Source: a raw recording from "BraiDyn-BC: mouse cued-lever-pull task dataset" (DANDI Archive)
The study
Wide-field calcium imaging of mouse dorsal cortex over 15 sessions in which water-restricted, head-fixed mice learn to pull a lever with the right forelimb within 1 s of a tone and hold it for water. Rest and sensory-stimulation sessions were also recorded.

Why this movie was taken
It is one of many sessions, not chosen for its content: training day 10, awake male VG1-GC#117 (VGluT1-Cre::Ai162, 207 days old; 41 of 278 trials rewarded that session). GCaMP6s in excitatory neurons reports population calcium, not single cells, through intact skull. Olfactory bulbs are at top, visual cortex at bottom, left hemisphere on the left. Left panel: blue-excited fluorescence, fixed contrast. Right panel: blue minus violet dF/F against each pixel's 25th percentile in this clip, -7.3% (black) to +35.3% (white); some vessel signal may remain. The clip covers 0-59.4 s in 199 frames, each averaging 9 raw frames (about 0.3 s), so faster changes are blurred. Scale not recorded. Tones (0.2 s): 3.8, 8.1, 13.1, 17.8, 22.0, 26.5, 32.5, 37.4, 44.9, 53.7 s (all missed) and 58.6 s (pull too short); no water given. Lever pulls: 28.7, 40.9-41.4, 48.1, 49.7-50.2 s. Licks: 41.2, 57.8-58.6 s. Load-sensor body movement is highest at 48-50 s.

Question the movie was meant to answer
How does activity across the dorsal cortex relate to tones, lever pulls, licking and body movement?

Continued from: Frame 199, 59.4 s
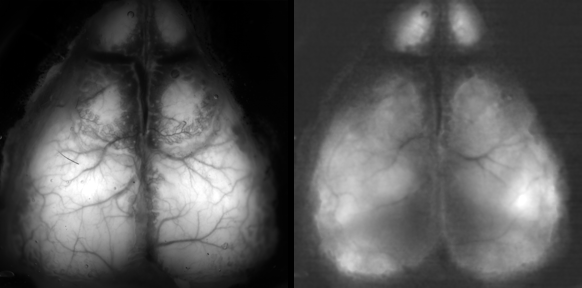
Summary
The dorsal cortex works as coupled, largely mirror-image regional networks, probably matched by callosal axons and shared thalamic or neuromodulatory input. In this mouse it switched repeatedly between two modes. In one, limb-trunk somatosensory and parietal neurons were active together with the olfactory bulbs, as at 0 s, 7.5 s, 16-17 s, 36-38 s, 41-42.5 s, 47-51 s and from 54 s. This mode accompanied body movement. In the other, frontal motor and lateral, probably whisker, somatosensory neurons fired in brief surges: 0.6-0.9 s (small), 2.7, 6.6, 14.4, 23.7, 30.9, 43.2 (small), 51.3 and 58.8 s. Most were over within a second, and several left frontal-lateral lows from lost drive, inhibition or partly corrected blood inflow. Posterior visual cortex gained little in most surges but activated on its own at 11.1, 19.8 and 29.7 s. A left-biased posterior activation peaked at 36.9-37.5 s. Anterolateral frontal cortex peaked alone at 45.0 s. From 53.4 s activity built slowly through licking to the final surge.

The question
The movie answers partly. Body movement fits best: across 2 s bins, limb-trunk activity and the bulbs followed the load sensor closely (rank correlations about 0.9 and 0.8), whereas frontal motor activity did not (about 0). Tones had no consistent effect: averaged over the ten missed tones, no area changed more than at shuffled times. Frontal cortex was active within 0.5 s of the 32.5, 44.9 and 58.6 s tones but not after most others. Pulls gave no repeatable left motor signal, and limb-trunk cortex began rising before the 28.7, 40.9 and 48.1 s pulls. Licking overlapped lateral activation that had started earlier. With no rewarded trials, few pulls and 0.3 s averaging, causes cannot be separated.

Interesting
1. The surges recurred irregularly, about 2 to 12 s apart, often near the start or end of a movement bout. They could mark arousal shifts or whisking bouts. Their fast collapse, present before blood correction too, and their frontal-lateral, symmetrical extent also recall the interictal-like events reported in some GCaMP6 lines, mostly of other genotypes (PMC5604087). I am confident of the recurrence, not of the cause. Unaveraged data, pupil and whisker video, and cortical LFP would separate these.

2. Posterior visual cortex gained little in most surges and was sometimes depressed before or during them, yet two of its solitary activations came when the mouse was nearly still. Frontal-whisker states may actively suppress it. I am moderately sure of the pattern, less of the mechanism. Silencing frontal cortex, or imaging visual inhibitory neurons, would test this.

3. Both bulbs swung strongly, following limb-trunk cortex by about 0.3-0.6 s rather than following surges. Sniffing that rises with body movement might link them. I am fairly confident of the link in this mouse, less of its cause, since breathing was not recorded and blood or motion could contribute. Recording respiration and imaging GCaMP-free controls would test it.

